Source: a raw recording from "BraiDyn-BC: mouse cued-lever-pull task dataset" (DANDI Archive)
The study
Wide-field calcium imaging of dorsal cortex in 25 mice over 15 sessions of motor learning. Water-restricted, head-fixed mice learn to pull a lever with the right forelimb within 1 s of a tone and hold it for a water drop.

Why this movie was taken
One of many recordings, not chosen for what it shows, collected to relate cortex-wide activity to movement and learning. Awake female VGluT1-Cre::Ai162 mouse, 209 days old, training day 10 of 15 (49 of 83 trials rewarded). GCaMP6s in excitatory neurons, seen through intact skull, reports population activity, not single cells. Olfactory bulbs at top, visual cortex at bottom, left hemisphere on the left. Left panel: blue-excited fluorescence, fixed contrast. Right panel: blue minus violet dF/F against each pixel's 25th percentile, -7.1% (black) to +35.9% (white); brighter = more active; some blood-flow signal remains on vessels. 199 frames, 0 to 59.4 s, about 0.3 s apart, each averaging 9 raw frames. No scale. Tones at 3.8, 11.4, 25.2, 51.1 s; water at 4.5, 11.8, 25.5, 51.4 s. Lever pulls and licking, often together, also occur between trials (e.g. 15.8-17.6, 20.1-21.8, 33.7-34.9, 46.5-47.4 s).

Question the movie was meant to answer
Does cortical activity change around tones, pulls, licking and reward, and if so where and when?

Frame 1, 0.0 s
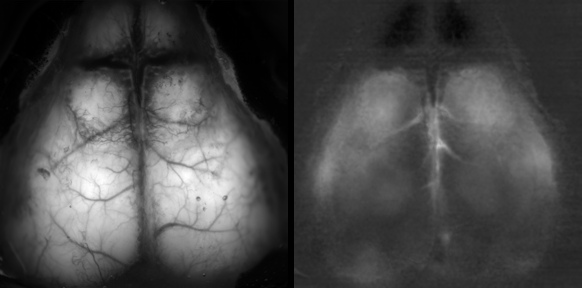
The dorsal cortex of an awake mouse is being filmed through intact skull. Its excitatory neurons carry GCaMP6s, which brightens when spiking lets calcium in, so each pixel sums the activity of many cell bodies and processes, with a decay lasting up to about a second. Frontal motor areas help plan and drive forelimb and tongue movements. Somatosensory cortex behind and lateral to them receives touch and limb feedback, while retrosplenial and visual cortex lie further back. The callosum links the hemispheres, so activity is often bilateral, even though the trained pull uses the right forelimb, controlled mainly by left motor cortex. The experiment asks how tone, pull, licking and water recruit these areas.

Now, 3.8 s before the first tone, the cortex is already active because the mouse is pulling the lever (0.0-0.5 s, with a lick contact at 0.2 s). Both frontal motor areas and the lateral margins, probably whisker or orofacial somatosensory cortex, sit about 12% above their own low baseline, roughly symmetrically, whereas medial parietal, retrosplenial and visual cortex are only slightly raised. The sharp signal along the sagittal sinus and its tributary veins most likely reflects residual blood signal rather than neuronal firing.

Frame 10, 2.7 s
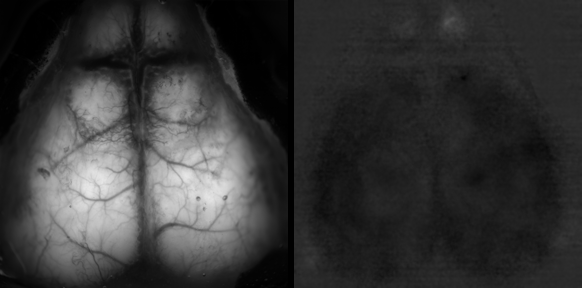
The uncued lever pull that opens the recording is followed by excitatory activity that passes from front to back and then dies out, all before the first tone. At 0.6 s, just after the pull ends, frontal motor cortex and lateral sensory cortex are active together on both sides. Frontal cortex fades first, while rounded parietal territories, probably hindlimb and trunk somatosensory cortex, peak near 1.2 s, more strongly on the left (about 19% against 12%). By 2.4 s they too have fallen, and at 2.7 s most cortex lies at or below its baseline. This sequence fits motor drive followed by limb and body feedback, though feedback is inferred from timing alone. The fast final drop implies that firing largely stopped, leaving only indicator decay.

The olfactory bulbs follow a different course, starting low, peaking around 1.8 s and fading last, perhaps with sniffing.

The venous signal vanished within 0.6 s, faster than a typical blood-flow response; its source is unclear.

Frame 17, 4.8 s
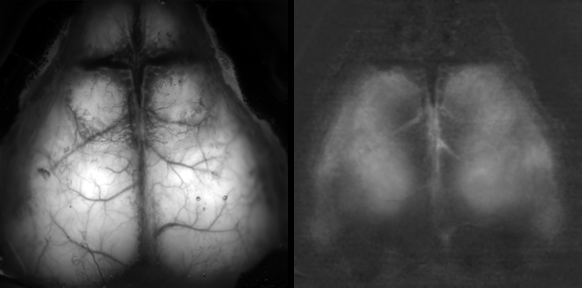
Excitatory activity swings from near-silence to broad, bilateral recruitment around the first tone and a rewarded pull. Cortex first sinks further, and by 3.3 s its lateral two-thirds lies well below baseline, while medial cortex falls less. This is probably a widespread lull in firing; body movement is also below average. Medial frontal and retrosplenial cortex rise first, at 3.6 s, but averaging may span the 3.8 s tone, so expectation and a sound response cannot be separated.

By 4.2 s frontal motor and somatosensory cortex are active on both sides. The lever and lick sensors respond only at 4.4-4.5 s, so this early rise precedes the recorded pull and probably includes preparation. Parietal and adjoining limb somatosensory cortex then strengthens, left slightly ahead of right at 4.5 s, which suits right-forelimb feedback. Activity at 4.8 s may add licking and reward. Medial frontal and retrosplenial cortex are now lower than their lateral neighbours, and visual cortex stays near baseline, so this is not uniform arousal.

Venous signal brightens, fades and returns within about 0.9 s. That is fast for blood flow, yet the image shifts sideways too little to explain it; a quick venous pressure or volume change with effort is possible.

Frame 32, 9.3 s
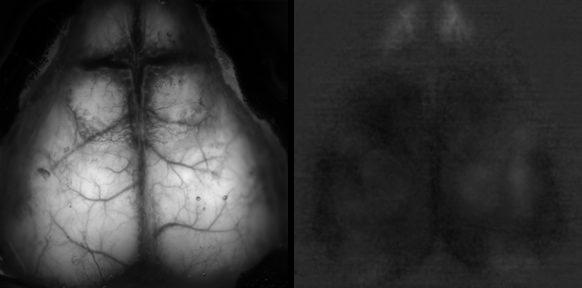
During and after the reward, excitatory activity narrows from a cortex-wide response to sustained firing in a few sensory areas, and then nearly all of it stops. Frontal motor cortex fades first and is near baseline by 7.2 s, although pulling and licking continue to 7.7 s. The paired parietal territories, probably hindlimb and trunk somatosensory cortex, stay active until about 8.7 s. Continuing movement probably drives them for most of that time, with posture and indicator decay adding the last second.

Visual cortex joins separately, on the right by 6.3 s and on both sides from 7.2 s, later stronger on the left; no visual cue is listed, so its drive is unclear. By 9.3 s most cortex has fallen below baseline, leaving a faint right lateral strip. This shared drop fits the end of movement, since body movement is low from 8 to 10 s.

The olfactory bulbs rise by 6.3 s and outlast this drop, so they again run later than cortex. The venous signal now fades over about 1.5 s, so blood flow remains a plausible contributor.

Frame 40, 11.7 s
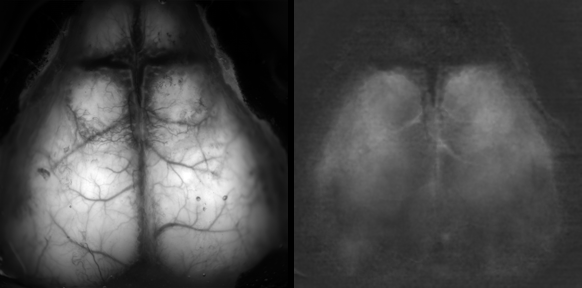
Excitatory cortex goes from near-silence to a second rewarded pull, and the medial network again leads. The right lateral strip, probably somatosensory, strengthens briefly at 9.6 s and is gone by 10.2 s, as the olfactory bulbs also fade. At 10.5 s medial frontal and retrosplenial cortex switch on together on both sides, while the parietal somatosensory territories stay below baseline. This pattern holds until 11.1 s, before the 11.4 s tone and with no pull or lick recorded, so neither sound nor a lever movement can have started it. That weakens a pure sound response for the similar rise at 3.6 s. Expectation, readiness or a spontaneous network event could explain both.

Frontal motor activity has broadened by 11.4 s, in a frame that may include the tone. By 11.7 s lateral motor and somatosensory cortex have caught up with or overtaken medial cortex bilaterally, as the pull and first licks begin at 11.8-11.9 s. Water comes at 11.8 s, so reward probably did not start this spread.

The venous signal reappears with this recruitment, abruptly for blood flow alone; a rapid venous pressure change with effort may contribute.

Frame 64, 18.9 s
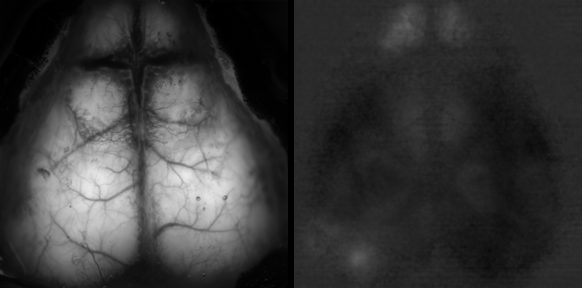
The second rewarded pull ends like the first, and an uncued bout then re-engages much of the same network. By 12.9 s, about 1 s after water, frontal motor cortex has largely faded while the paired parietal territories, probably hindlimb and trunk somatosensory cortex, are near their peak, right stronger. They decline as pulling and licking continue to 14.8 s and nearly shut off by 15.3 s. Visual cortex, on the left since about 13 s, then brightens on both sides to about 10% at 15.6 s, in the pause between movements; its drive is separate and still unexplained.

During the pulling and licking of 15.8-17.6 s, frontal and lateral cortex rise modestly and parietal cortex returns strongly. From 16.8 s the left side extends anterolaterally more than the right, perhaps adding right-forelimb feedback. With no tone or water, movement or posture is the likelier driver. By 18.9 s most cortex is below baseline, leaving a faint medial frontal pair and a left visual spot.

The olfactory bulbs are lowest at 12.0-12.3 and 16.2-16.5 s and rebound within one to two seconds, so their course looks like a lag behind movement, from sniffing or residual blood flow.

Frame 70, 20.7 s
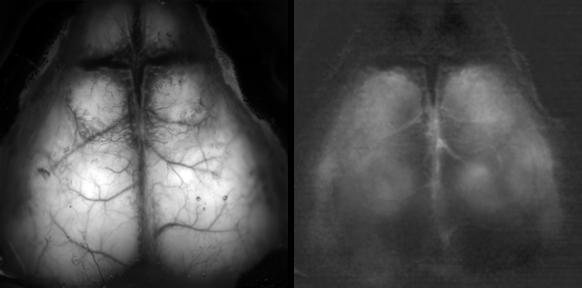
Excitatory cortex falls into another deep lull and then launches an uncued movement bout, with frontal cortex ahead of parietal. By 19.5 s lateral, probably somatosensory, cortex is far below baseline on both sides while medial cortex falls less, as before the first tone; the mouse is nearly still, with body movement at a tenth of its average from 18 to 20 s. Visual cortex sinks at 19.8 s as the left lateral trough begins to lift, so the lull is not synchronous.

At 20.1 s, as pulling and licking begin without a tone, frontal motor cortex rises on both sides while parietal territories stay low. Those switch on by 20.4 s, right stronger, fitting motor drive followed by body feedback; the right bias argues against right-forelimb feedback alone. Medial cortex shows no clear rise above baseline beforehand, so its strong lead at 10.5 s is not required for movement and may reflect expectation.

The olfactory bulbs dip again around this onset, supporting their link to movement, and the venous signal again jumps within one frame.

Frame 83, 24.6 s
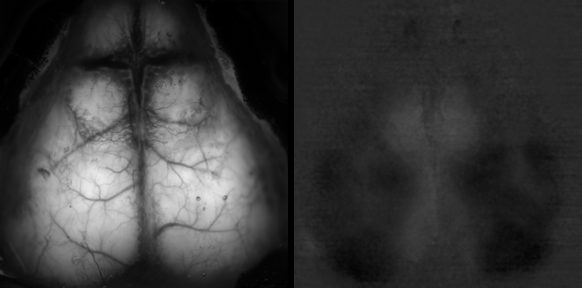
The uncued pull and lick bout runs to its end, and excitatory activity passes from frontal to parietal to visual cortex before falling into a lull. By 21.3 s frontal motor cortex is fading while the parietal territories, probably hindlimb and trunk somatosensory cortex, brighten on both sides. They peak at 21.6-21.9 s, as movement ends, with the right spreading anterolaterally. The left matched or exceeded the right at 21.3 s, so the earlier right bias was transient and says little about which limb was used.

Visual cortex joins bilaterally by 22.8 s, after movement, while the olfactory bulbs peak. Visual cortex also rose late in earlier bouts, so I would no longer call its drive separate; post-movement arousal or residual blood flow could explain it.

The lull is then interrupted along the midline. Medial frontal and, more weakly, retrosplenial cortex rise on both sides at 24.3 s, without a recorded pull or lick, and by 24.6 s are fading but still above their suppressed lateral neighbours, 0.6 s before the next tone. A fainter medial frontal pair at 18.9 s preceded no tone, so this may mark waiting or readiness rather than anticipation of the sound.

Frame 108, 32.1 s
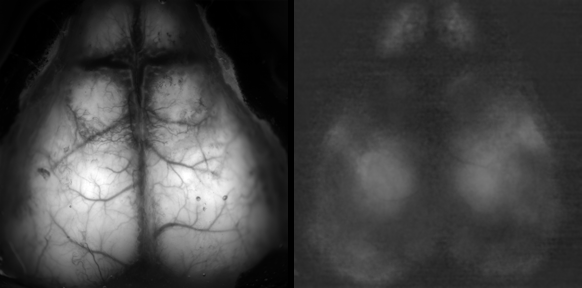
A third rewarded pull drives the same front-to-back sequence, and a smaller uncued pull then repeats it. Water at 25.5 s, only 0.3 s after the tone, implies a very prompt pull. By 25.8 s frontal motor and lateral, probably somatosensory, cortex are strongly active on both sides, while parietal territories are only moderate and visual cortex is low. Parietal territories are brighter at 27.0 s, right stronger, as visual cortex joins. Frontal cortex has largely faded by 28.2 s, although pulling and licking last to 29.4 s, and by 29.7 s mainly lateral strips, visual patches and olfactory bulbs remain.

At 30.9 s frontal cortex rises again bilaterally during a short pull and lick (30.5-30.9 s) without tone or water, followed at 31.8-32.1 s by parietal cortex, with the right spreading anterolaterally. The sequence therefore needs neither cue nor reward.

No medial frontal pair stands out at 29.7 s; weak medial and retrosplenial signal appears only at 30.6 s, with the pull itself, so a long medial lead is not obligatory. Venous brightening and the bulb dip recur together at both frontal phases, so a shared blood-related residue is possible, rather than bulb neurons falling silent.

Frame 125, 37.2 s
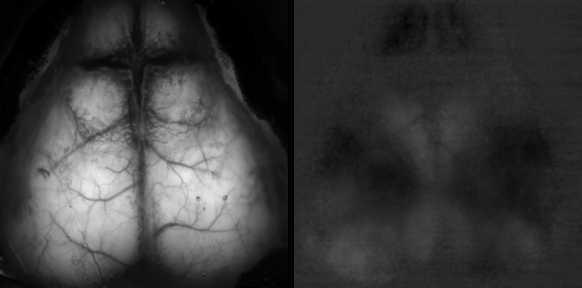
Another uncued pull-and-lick bout recruits the cortex in sequence, this time with a clear medial lead. Medial frontal and retrosplenial cortex are mildly active on both sides at 33.0-33.3 s, beginning about 0.7 s before movement, as the earlier parietal activity fades. No tone is near, so self-initiated readiness fits better than the tone expectation I suggested at 20.7 s, though the lead is not present before every bout.

By 33.9 s frontal motor cortex is broadly active while posterolateral cortex is suppressed. At 34.8 s parietal and adjoining, probably limb, somatosensory cortex is much stronger on the right (about 16-19% against 10-13%), so trained right-forelimb feedback alone cannot explain it; left-limb or posture signals may add.

Activity collapses within about a second and by 36.3 s is below baseline almost everywhere, including visual cortex. By 37.2 s medial frontal, retrosplenial and left visual cortex recover while lateral somatosensory cortex stays low, in a quiet state with little body movement. The bulbs now dip without venous brightening, weakening a purely shared vascular explanation and favouring a delayed echo of the cortical trough.

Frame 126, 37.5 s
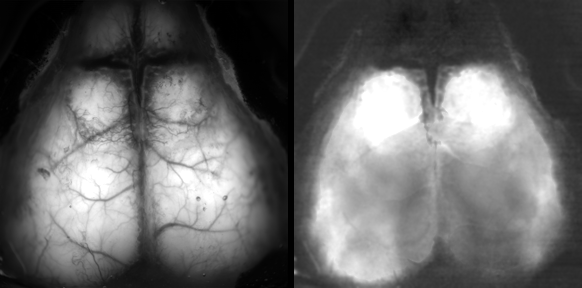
Excitatory cortex erupts from its quiet state into a new bout within a single 0.3 s step, led by frontal motor cortex, as an uncued lever pull (37.5-38.3 s) and licking (from 37.6 s) begin. Both frontal territories go from just above baseline to the top of the dF/F scale, where about half of each is clipped, so their true peak is hidden. The lateral, probably whisker or orofacial, margins and left posterior, probably visual, cortex also rise strongly, while medial parietal and retrosplenial cortex rise less. Motor drive for the pull and tongue fits the place and timing. Earlier pulls produced a rise several times smaller, so an added startle-like or abnormally synchronous discharge is possible.

The medial frontal and retrosplenial activity at 37.2 s, which I called a quiet state, may instead have been a lead-in. The rise is mainly calcium signal: raw fluorescence also brightens by about a third in frontal cortex, and the brain shifts no more than in ordinary bouts. The bulbs were low before this onset and remain so, so their dip cannot simply be caused by it.

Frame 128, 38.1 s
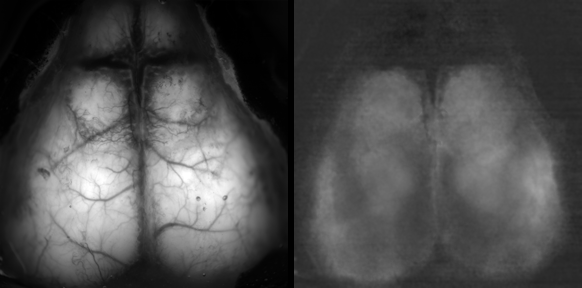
The frontal burst collapses almost as fast as it appeared, and excitatory activity shifts toward sensory cortex, while the uncued pull and licking are still under way. Both frontal motor areas fall from the top of the scale to roughly half by 37.8 s and to about 10% above baseline by 38.1 s. The left posterior, probably visual, activity fades with them. Meanwhile the paired parietal territories, probably hindlimb and trunk somatosensory cortex, lose much less and so emerge from their fading surroundings, right slightly stronger. The right lateral sensory margin is now the most active region, while retrosplenial cortex stays low. This suits a brief motor command followed by body and face feedback.

The frontal signal halves in roughly 0.4 s. In other GCaMP6s mice cortical neurons take about 0.4-0.5 s to lose half their signal after a response (PMC4177405), so frontal firing must have nearly stopped right after the peak, leaving mostly indicator decay. A discharge this brief differs from the sustained frontal activity of earlier bouts. The olfactory bulbs remain low, with no rebound yet.

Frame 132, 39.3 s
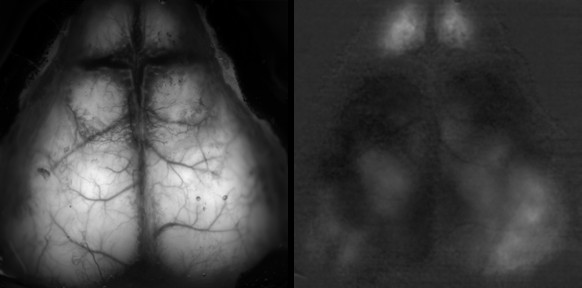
Excitatory activity drains out of frontal cortex and lasts longer in sensory areas, the usual end of a bout. Frontal motor cortex is near baseline on both sides by 38.7 s and below it by 39.3 s. The paired parietal territories, probably hindlimb and trunk somatosensory cortex, hold until about 39.0 s and then fade, suggesting body feedback from the pull and from a second brief one at 38.7-38.9 s. On the right, the strongest activity shifts from the lateral margin to posterolateral cortex, probably the border of whisker somatosensory and visual cortex; the left has only a weak counterpart. One-sided whisker or body contact could explain this, but whiskers were not recorded.

The olfactory bulbs brighten from 38.7 s and are strong by 39.0 s, about 1.5 s after the frontal peak. This delayed rebound supports a lag behind the bout, from sniffing or residual blood flow. Frontal cortex dips lowest soon after its burst, so uncorrected blood flow may deepen it; my earlier "lulls" may therefore not be purely reduced firing.

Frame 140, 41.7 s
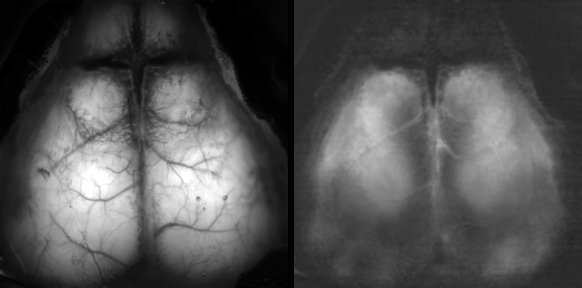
Excitatory cortex sinks into another deep lull and then enters a new bilateral bout with no tone or water. The trough shifts from frontal toward lateral and posterior cortex, reaching its floor there around 40.2 s. Left posterior, probably visual, cortex falls deeper than the right, which had been more active. Blood flow following local activity therefore does not easily explain the whole lull, and reduced firing probably contributes.

Small, paired parietal territories, probably hindlimb or trunk somatosensory cortex, stand out at 40.2-40.5 s, perhaps from held posture. Right visual cortex recovers first, at 40.8 s, and is about 10% above baseline at 41.1 s, when frontal and parietal cortex have barely begun to rise; there is no medial lead. By 41.4 s frontal, lateral and parietal cortex are all active together, and they strengthen by 41.7 s while medial cortex stays lower. A single lick contact at 41.3 s is the only event recorded here, so mouth movement or preparation for a further movement could drive this.

The olfactory bulbs were already fading before this onset, so at least part of their dip is the end of the previous rebound. Venous signal again peaks early.

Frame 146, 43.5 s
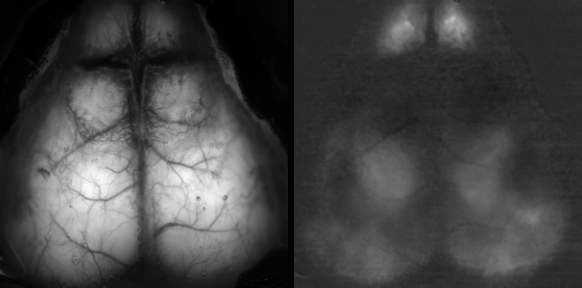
The uncued bout runs its course, and excitatory activity retreats from frontal cortex into body-sensory and visual areas. The paired parietal territories, probably hindlimb and trunk somatosensory cortex, peak at 42.0 s, as a short pull and lick (42.0-42.3 s) are recorded, while frontal and lateral cortex are still strong. Frontal activity began before this pull, so it may include preparation. Frontal cortex then fades on both sides, nearing baseline by 43.2 s and dropping slightly below it at 43.5 s. On the right, activity persists in an anterolateral extension, possibly forelimb cortex. Further brief pulls at 42.9 and 43.2-43.4 s, with strong body movement, fit continuing limb or posture feedback, yet they did not revive frontal cortex.

Visual cortex strengthens by 42.6 s, and a small right posterolateral focus stands out again, as at 39.3 s. The lateral cortex in front of it, probably whisker cortex, is now low, so my one-sided whisker-contact idea looks weaker; a higher visual or parietal association area is plausible.

The olfactory bulbs rise clearly from 42.6 s and are bright by 43.2 s, over a second after the cortical peak, again supporting a lag; sniffing and residual blood flow remain inseparable.

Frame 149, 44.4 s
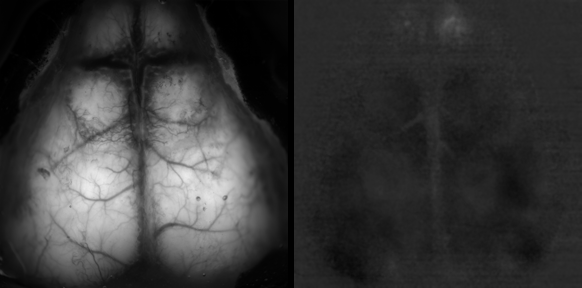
Excitatory cortex completes the bout by falling into another lull, which sweeps from front to back in the same order as the preceding activity. Frontal motor cortex sinks further below baseline on both sides by 43.8 s, while the parietal, probably hindlimb and trunk somatosensory, territories and visual cortex are still fading. Frontal, including medial frontal, and lateral sensory cortex are lowest at 44.1 s. By 44.4 s frontal cortex is already recovering, and the trough lies in right lateral and both posterolateral regions, including near the right focus that was active at 43.5 s. Each area may therefore pass from activity into reduced firing, though a blood-flow undershoot could deepen the dip. Unlike in earlier lulls, medial frontal cortex falls as far as its neighbours; parietal and retrosplenial cortex stay near baseline.

The olfactory bulbs fade late, left before right, consistent with their lag.

The sagittal sinus signal emerges gradually over about 0.6 s with no cortical burst, so slow blood flow fits here better than at the abrupt bout onsets.

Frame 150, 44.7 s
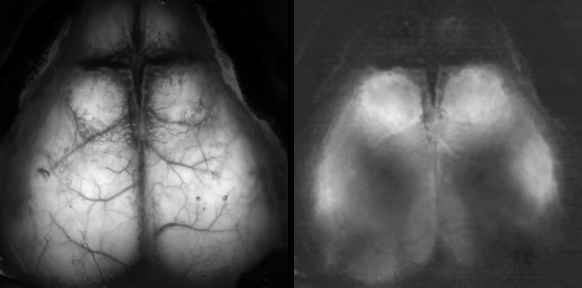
Excitatory cortex jumps from its lull into a new bilateral burst within one 0.3 s step, recruiting frontal motor and lateral sensory cortex together. Both frontal territories, medial parts included, go from below baseline to about 23% above it, and paired lateral strips, probably whisker or orofacial somatosensory cortex, rise almost as much. In an anaesthetised mouse of the same study, whisker stimulation drives a similar lateral and frontal pair. The parietal, probably hindlimb and trunk, territories between them stay only slightly above baseline. No tone, water, pull or lick is recorded, and body movement is only 0.3 of average from 44 to 46 s. Whisking or another face movement, startle, or an internally generated synchronous discharge could each explain it; brief bilateral frontal and lateral flashes are known from some GCaMP6 mouse lines (PMC5604087).

Retrosplenial cortex and left visual cortex rise more weakly in the same step. Neither was clearly active at 44.4 s, so this burst shows no medial lead.

The left frontal activity again ends sharply along its vein, but the brain hardly shifts and raw fluorescence brightens by about a quarter, so the rise is mainly calcium signal. The olfactory bulbs complete their delayed fade as cortex reactivates.

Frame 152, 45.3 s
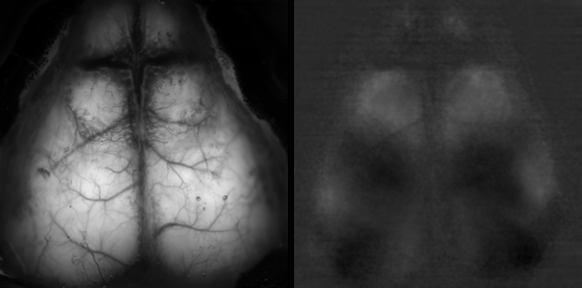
The burst collapses within 0.6 s without spreading to parietal cortex, breaking the usual front-to-back sequence. Frontal motor cortex and the paired lateral strips, probably whisker or orofacial somatosensory cortex, dim together on both sides, modestly by 45.0 s and then steeply, leaving only faint activity at 45.3 s. The parietal, probably hindlimb and trunk somatosensory, territories never brighten and instead sink below baseline, so no limb or posture feedback appears. With no pull or lick and little body movement recorded, that absence fits a brief whisker or face movement or a discharge without movement; parietal recruitment is not an automatic consequence of frontal activity.

Retrosplenial and left visual cortex lose their rise, and both posterolateral regions fall well below baseline. The last step, from 19% to 6% in 0.3 s, is faster than the usual GCaMP6s half-decay of about 0.4-0.5 s (PMC4177405), so a negative blood-related signal may add to the loss and deepen the posterior trough. The olfactory bulbs show at most a faint rise, mainly on the right.

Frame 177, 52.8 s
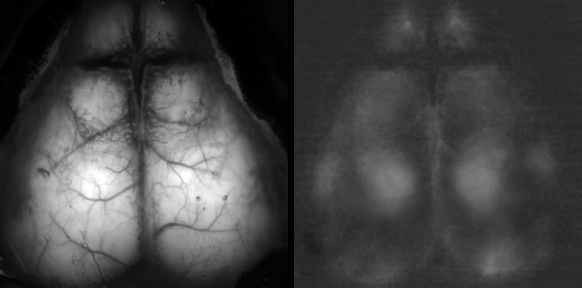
Excitatory cortex runs through an uncued pull-and-lick bout, an abrupt burst in visual and retrosplenial cortex, and a fourth rewarded pull. Through the lull before the bout, a right posterolateral focus stays active (45.6-46.2 s). At 46.5 s, as listed movement begins, frontal and lateral cortex are only modestly active. By 47.7 s frontal cortex is near baseline and parietal territories are strong on both sides, extending anterolaterally, perhaps into forelimb somatosensory cortex.

By 49.2 s lateral and parietal cortex are far below baseline. Within one step, at 49.5 s, visual cortex (left about 19%, right 9%) and retrosplenial cortex (12-16%) flare while somatosensory cortex stays suppressed. Frontal and lateral cortex follow at 49.8 s, reversing the usual order. No cue, pull or lick is recorded and the mouse moves little, so vision, arousal or spontaneous synchrony may drive it. The mild frontal and retrosplenial activity at 50.4 s, before the 51.1 s tone, is its fading remainder rather than clear readiness.

Frontal, lateral and parietal cortex are broadly active at 51.6 s, just after pull and water at 51.4 s. At 52.8 s activity has narrowed mainly to compact parietal foci, probably hindlimb and trunk cortex, nearly symmetric, with smaller lateral and right visual patches, fitting continuing body feedback. The olfactory bulbs again rebound late.

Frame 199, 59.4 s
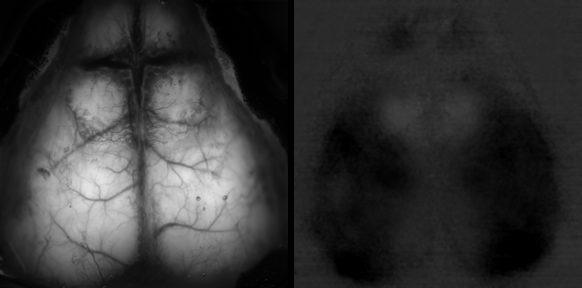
Excitatory cortex sustains body-sensory activity after the fourth reward, is re-engaged by another bout, and ends in a deep lull. Frontal cortex fades by 54.9 s, yet the parietal, probably hindlimb and trunk, territories stay active as pulling and licking last to 54.6-54.8 s, suggesting continued movement feedback. The left one extends anterolaterally, possibly into forelimb cortex, which suits right-forelimb feedback, though earlier bouts often favoured the right.

At 56.1 s, in an uncued pull-and-lick bout (55.3-56.7 s), frontal and lateral cortex are active again on both sides, and left parietal activity broadens. Frontal cortex has faded by 57.3 s as visual cortex joins, after the main movement; at 58.2 s left visual cortex outlasts the rest.

At 58.8 s medial frontal (about 8%), retrosplenial and lateral strips rise briefly in a still mouse. By 59.4 s lateral, parietal and visual cortex are far below baseline, with only the fading medial frontal pair left, as at 24.6 s. Whether it precedes movement is unknown because the recording ends. The olfactory bulbs rebound at 57.3-57.6 s and then dip without a new bout, supporting a delayed echo. Across the minute, the front-to-parietal sequence recurs with or without cue and reward, so movement explains it best; the abrupt bursts at 44.7 and 49.5 s do not fit that rule.

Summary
The excitatory cortex of this mouse alternates between bilateral bursts and deep lulls. Most bursts follow one order. Frontal motor and lateral sensory cortex lead, parietal, probably hindlimb and trunk somatosensory, territories peak about 0.5-1.5 s later, and visual cortex often joins last. This suits motor drive followed by limb, face and posture feedback. The sequence accompanied rewarded pulls (around 4.2-9, 11.4-15, 25.5-29.7 and 51.6-55 s) and uncued pulls, mostly with licking (0-2.4, 15.8-18, 20.1-24, 30.6-32.4, 33.7-36, 37.5-39.3, 41.4-43.5, 46.5-48 and 55.3-58 s). Parietal and lateral activity follow body movement best (r about 0.65-0.7 over 2 s bins); medial cortex hardly does (0.1-0.2). Two abrupt bursts had no pull, lick or strong movement: a frontal-lateral one at 44.7 s without parietal spread, and a visual-retrosplenial one at 49.5 s that reached frontal cortex afterwards. Lulls at 3.3, 9.3, 19.5, 36.6, 49.2 and 59.4 s came with below-average body movement and were usually deepest laterally. They probably reflect reduced firing, perhaps deepened by uncorrected blood flow.

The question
Partly. Cortical activity clearly changes around pulling and licking: frontal and lateral cortex first (20.1, 33.9 s), then parietal cortex (21.9, 34.8 s), on both sides. Similar uncued sequences show that neither tone nor water is required. Tone and reward effects remain unresolved, because pull and water follow each tone by only 0.3-0.7 s and each frame averages 0.3 s. Medial frontal and retrosplenial cortex rose before the tone at 10.5 and 24.3 s, but also before an uncued bout (33.0 s), so readiness fits better than a sound response; activity before the 51.1 s tone is the remainder of the 49.5 s burst. Pulling and licking cannot be separated, consistent left dominance is absent, and one session cannot show learning.

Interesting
1. Abrupt, very bright bursts rise within 0.3 s (37.5 s with a pull; 44.7 and 49.5 s without one). In-plane brain movement is too small to cause them, and similar bursts occur in this mouse on training days 3 and 5, often at pulls. They could be motor, startle or arousal responses, or the interictal-like flashes known from some GCaMP6 lines (PMC5604087). Occurrence: sure; cause: unsure. Test with field-potential recording and face video.

2. Medial frontal and retrosplenial cortex rise briefly while lateral cortex is quiet (10.5, 24.3, 33.0, 58.8 s), the first three 0.7-1.3 s before a pull. The rise is absent before other pulls (20.1, 46.5 s), so it could mark readiness or waiting. Pattern: fairly sure; meaning: unsure. Align many rises to next-movement time, record spiking there, and silence the area optogenetically.

3. The olfactory bulbs are low at many bout onsets and follow frontal activity by about 1.5 s (r about 0.67; dark at 37.5 s, bright by 39.0 s). Visual cortex also joins late, as movement pauses or ends (15.6, 22.8, 57.6 s), without a listed cue. Sniffing, arousal, self-motion signals or delayed blood flow could contribute. Timing: fairly sure; neuronal origin: unsure. Measure respiration, pupil and the violet channel separately, and repeat with calcium-insensitive GFP.

